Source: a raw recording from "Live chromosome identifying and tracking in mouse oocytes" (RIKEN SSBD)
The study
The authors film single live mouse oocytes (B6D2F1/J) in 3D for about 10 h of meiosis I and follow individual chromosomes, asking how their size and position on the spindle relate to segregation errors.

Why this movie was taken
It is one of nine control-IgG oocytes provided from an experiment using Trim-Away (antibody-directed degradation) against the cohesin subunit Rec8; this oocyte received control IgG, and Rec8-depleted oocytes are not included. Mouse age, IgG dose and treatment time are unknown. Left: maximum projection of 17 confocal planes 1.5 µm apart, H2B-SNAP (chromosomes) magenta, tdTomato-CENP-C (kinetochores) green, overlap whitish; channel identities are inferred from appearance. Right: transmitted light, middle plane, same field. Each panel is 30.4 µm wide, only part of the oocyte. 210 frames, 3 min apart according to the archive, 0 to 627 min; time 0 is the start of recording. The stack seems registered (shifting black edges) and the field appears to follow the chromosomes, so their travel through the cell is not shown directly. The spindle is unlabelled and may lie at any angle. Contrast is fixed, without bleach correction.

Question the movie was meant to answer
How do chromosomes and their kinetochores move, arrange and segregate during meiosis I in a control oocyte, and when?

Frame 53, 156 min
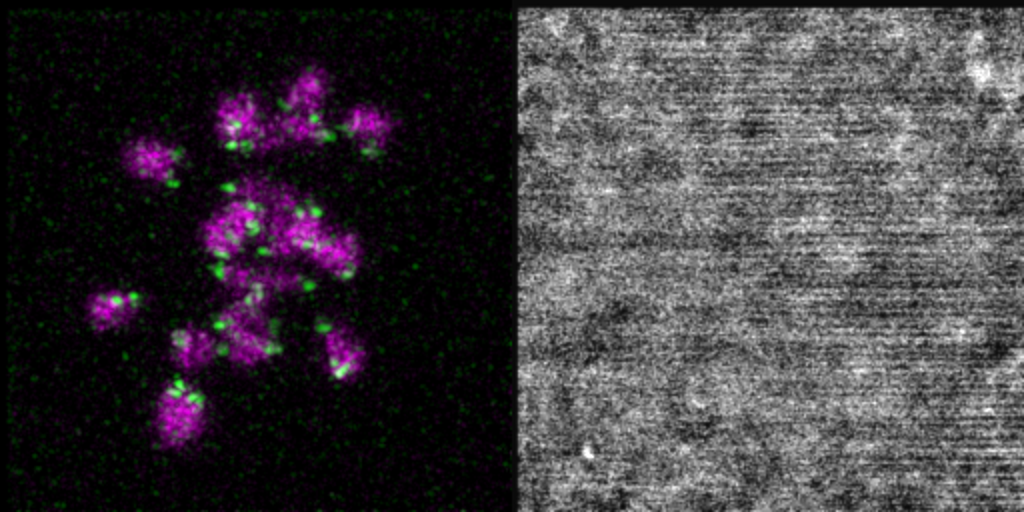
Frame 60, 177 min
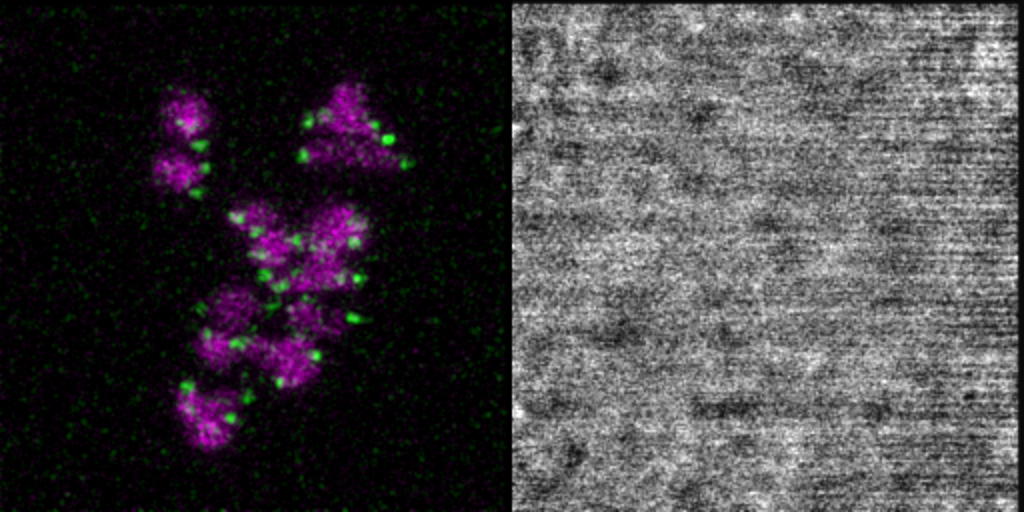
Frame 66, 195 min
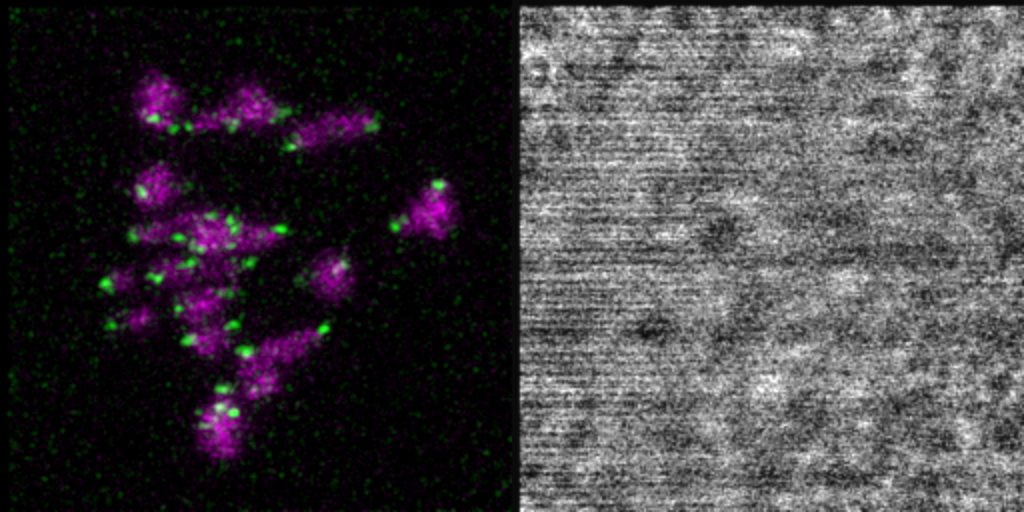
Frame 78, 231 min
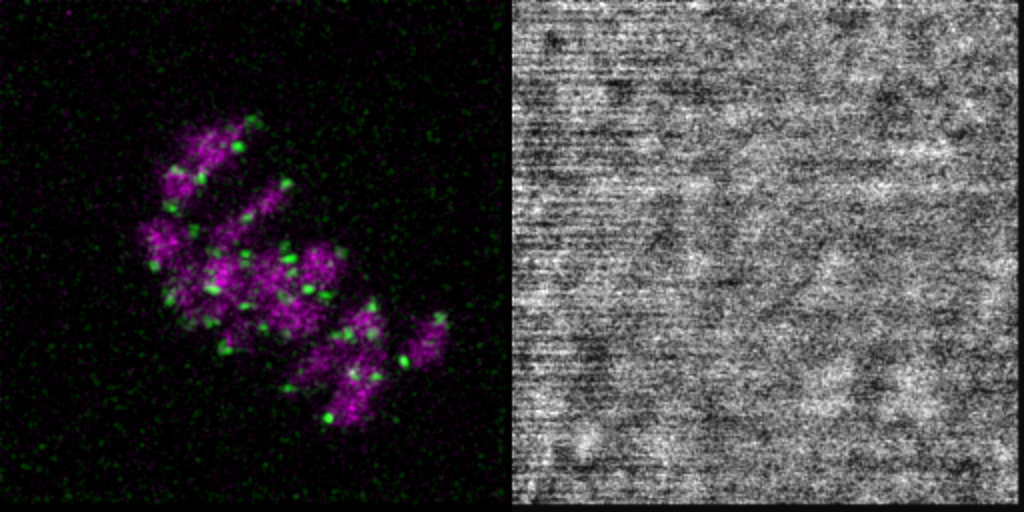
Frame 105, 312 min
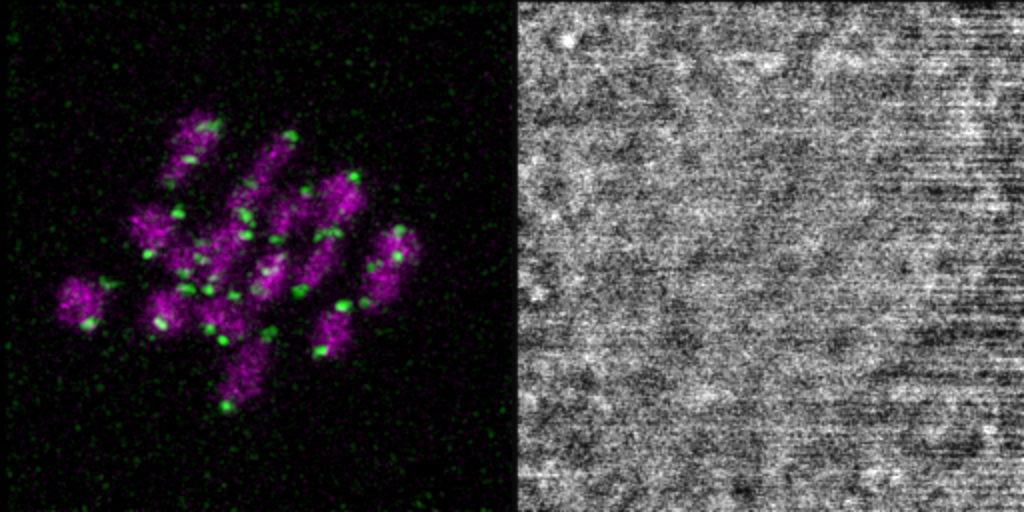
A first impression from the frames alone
The division axis turns mostly in one direction, by roughly a right angle or more. Seen: stretched bivalents slope slightly one way at 141 min, lie nearly horizontal with the opposite slope by 195 min, are clearly oblique by 231 to 249 min, stay steep through about 375 min and are near vertical by 429 min. The two sets at 453 min separate along an axis turned slightly past vertical. By eye the total is about 90 to 120 degrees, with some reversals and the fastest turn between about 195 and 249 min, as the bivalents gather into an oblique band. The notes mention only a 25 to 30 degree turn at 231 min. Inference: the spindle may rotate actively during assembly, an asymmetric force may turn it, or the whole oocyte may roll. Translation-based tracking of the chromosomes would not remove rotation.

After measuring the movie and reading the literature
Chromosome group turns, then stretch direction shifts again
In one maturing mouse egg the direction in which chromosome pairs are stretched swings by about 100 degrees in the flat image, in two steps: in the first the whole chromosome group turned about 30 degrees while the surrounding granules did not, but the cause of the second, just before division, could not be settled.

The test that would settle this, a 3D axis, cannot be run: only projections are supplied.

During meiosis I the paired chromosomes (bivalents) become stretched along the spindle axis, so their common direction reports how the unlabelled spindle lies. The first reader saw it turn by 90 to 120 degrees before anaphase. Two measures confirm a net projected change of about 100 degrees, from near horizontal at 189 min to 106 degrees at 441 min, continuous with the anaphase axis of 107 to 111 degrees. Before about 185 min there is no common axis to measure, so the earliest part of the claim falls away.

The change comes in two phases. Between 195 and 237 min the whole chromosome group turns by 32 degrees [16, 49] while the granules turn by 2 [-7, 10], and an imposed rotation is recovered. So the chromosomes, and by inference the spindle, turned relative to the cytoplasm. Extended to 297 min the group sum is 42 [5, 73], but it is no longer resolved from zero when every third frame is compared. This separation from the granules is clear in 1 of 4 oocytes. An early turn of the chromosome group in the same sense is resolved in 3 of 4 oocytes at one-frame steps and 2 of 4 at three-frame steps.

The direction then stays between 50 and 71 degrees for about 95 min. From about 393 to 441 min the bivalents swing by about 40 degrees while the group as a whole does not rotate (-3 [-30, 23]; an imposed 45 degrees is recovered). A spindle seen partly end-on that changes its tilt would do this, and projection would exaggerate it. But granules turned by 24 [6, 44] in the same period, and one long-gap comparison favours an in-plane turn. The cause of this phase is unsettled.

The projected direction changes by tens of degrees in 4 of 4 control oocytes, but not in one consistent sense: L2 turns one way and then back. There the late turn happens while the cell edge stays on the same side of the spindle.

Spindle rotation in mouse meiosis I is already on record: PMC4507009 notes one and defines the axis from kinetochore pairs. What is left as new is an angle time course in one oocyte. I did not have the source paper. No force, cause or link to migration was tested. The finding is real but ordinary, and the demonstrated turn relative to the cytoplasm is about 30 degrees, not a right angle.

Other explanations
1. Whole oocyte or its cytoplasm rolls in plane. First phase: granules +2 [-7, 10] with a working control speak against it, about 8 %. Second phase: granules +24 [6, 44] speak for it, the chromosome pattern -3 [-30, 23] against, about 20 %; the cortex is not in view. In L2 the axis turns about 69 deg over frames 130-154 while the cortex stays lower left, against rolling about the oocyte centre there. In L4 late granules turn +31 [13, 45], so rolling is not excluded there. Rolling about an in-plane axis is excluded in neither phase.
2. True in-plane turn of the chromosome group in the second phase. For: the match of frames 130 and 148 (+37, 0.68 against 0.63). Against: upper bounds of 23 to 28 deg for the summed rotation, neighbouring long gaps near 0. About 15 %.
3. Bivalents realign or shear across a fixed plate. First phase: against, the group itself turns and the result holds after extra blurring, +34 [19, 51]; about 7 %. Second phase: about 15 %.
4. Registration or stage rotation artefact. Granules and image would turn together; they do not in the first phase. About 2 %.
5. Projection of a 3D tumble mimicking the first turn: would still be reorientation, but not in plane; not separable without depth.

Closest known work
Nearest: PMC4507009 (opened in passages). Live kinetochore tracking in mouse oocytes, meiosis I; the axis is the mean orientation of inter-homologous kinetochore axes, and a legend says 'Note that the spindle rotated before (vi)'. Same: species, division and event. Left as new: only a projected angle time course and a granule comparison in one control oocyte.
PMC6168559 (opened in passages): MI spindles usually perpendicular to the cortex at anaphase onset, some not; cites conflicting views on a 90 deg rotation after anaphase; restricts measurements to spindles staying in the horizontal plane. Differs: anaphase and cortex.
PMC8448345 (opened in passages): spindle rotation in activated meiosis II eggs, direction stochastic; says the MI spindle assembles centrally and relocates to the nearest cortex. Differs: meiosis II.
PMC6063951 (opened in passages): rotation of single bivalents relative to the spindle 2-6 h after NEBD; spindle migration after 6 h. Differs: not the whole spindle.
PMC6959240 and PMC3128265 (not opened, abstracts only): actin-based MI spindle positioning.

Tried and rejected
Artefact check: maximum projection can turn tilt into an apparent swing, which is a leading reading of the second phase, and hides whether the first was in plane. The 5-frame axis smoothing lowers the frame 66-80 change to 21 deg. Phase limits were chosen after seeing the axis curve. Chromosomes are projected over 17 planes but granules come from one plane, so depths differ.
Went against my reading or failed:
- Late granules +24 [6, 44] in the annulus.
- First phase to frame 100 not resolved from zero with 3-frame gaps.
- Match of frames 130 and 148, +37.
- Outer-ring granules -29 [-57, -7] at frames 100-130 with a stable axis; annulus -19 +/- 14.
- Inner-disc granule sums too noisy. With imposed rotation the granule sums rose by 35, 48 and 47 deg for 32, 42 and 45 imposed.
- In L2, L4 and L1 late, chromosome sums (+35, +46, +12) fall short of the axis change (+69, +55, +34), intervals wide.
- Ellipse axis too round after frame 88; first rotation script crashed, rerun; match of frames 64 and 100 hit the search limit at -60.
- K-means split before sets are apart gives meaningless axes.
- Comparison with oocytes filmed alongside: not possible, the other movies have another date.

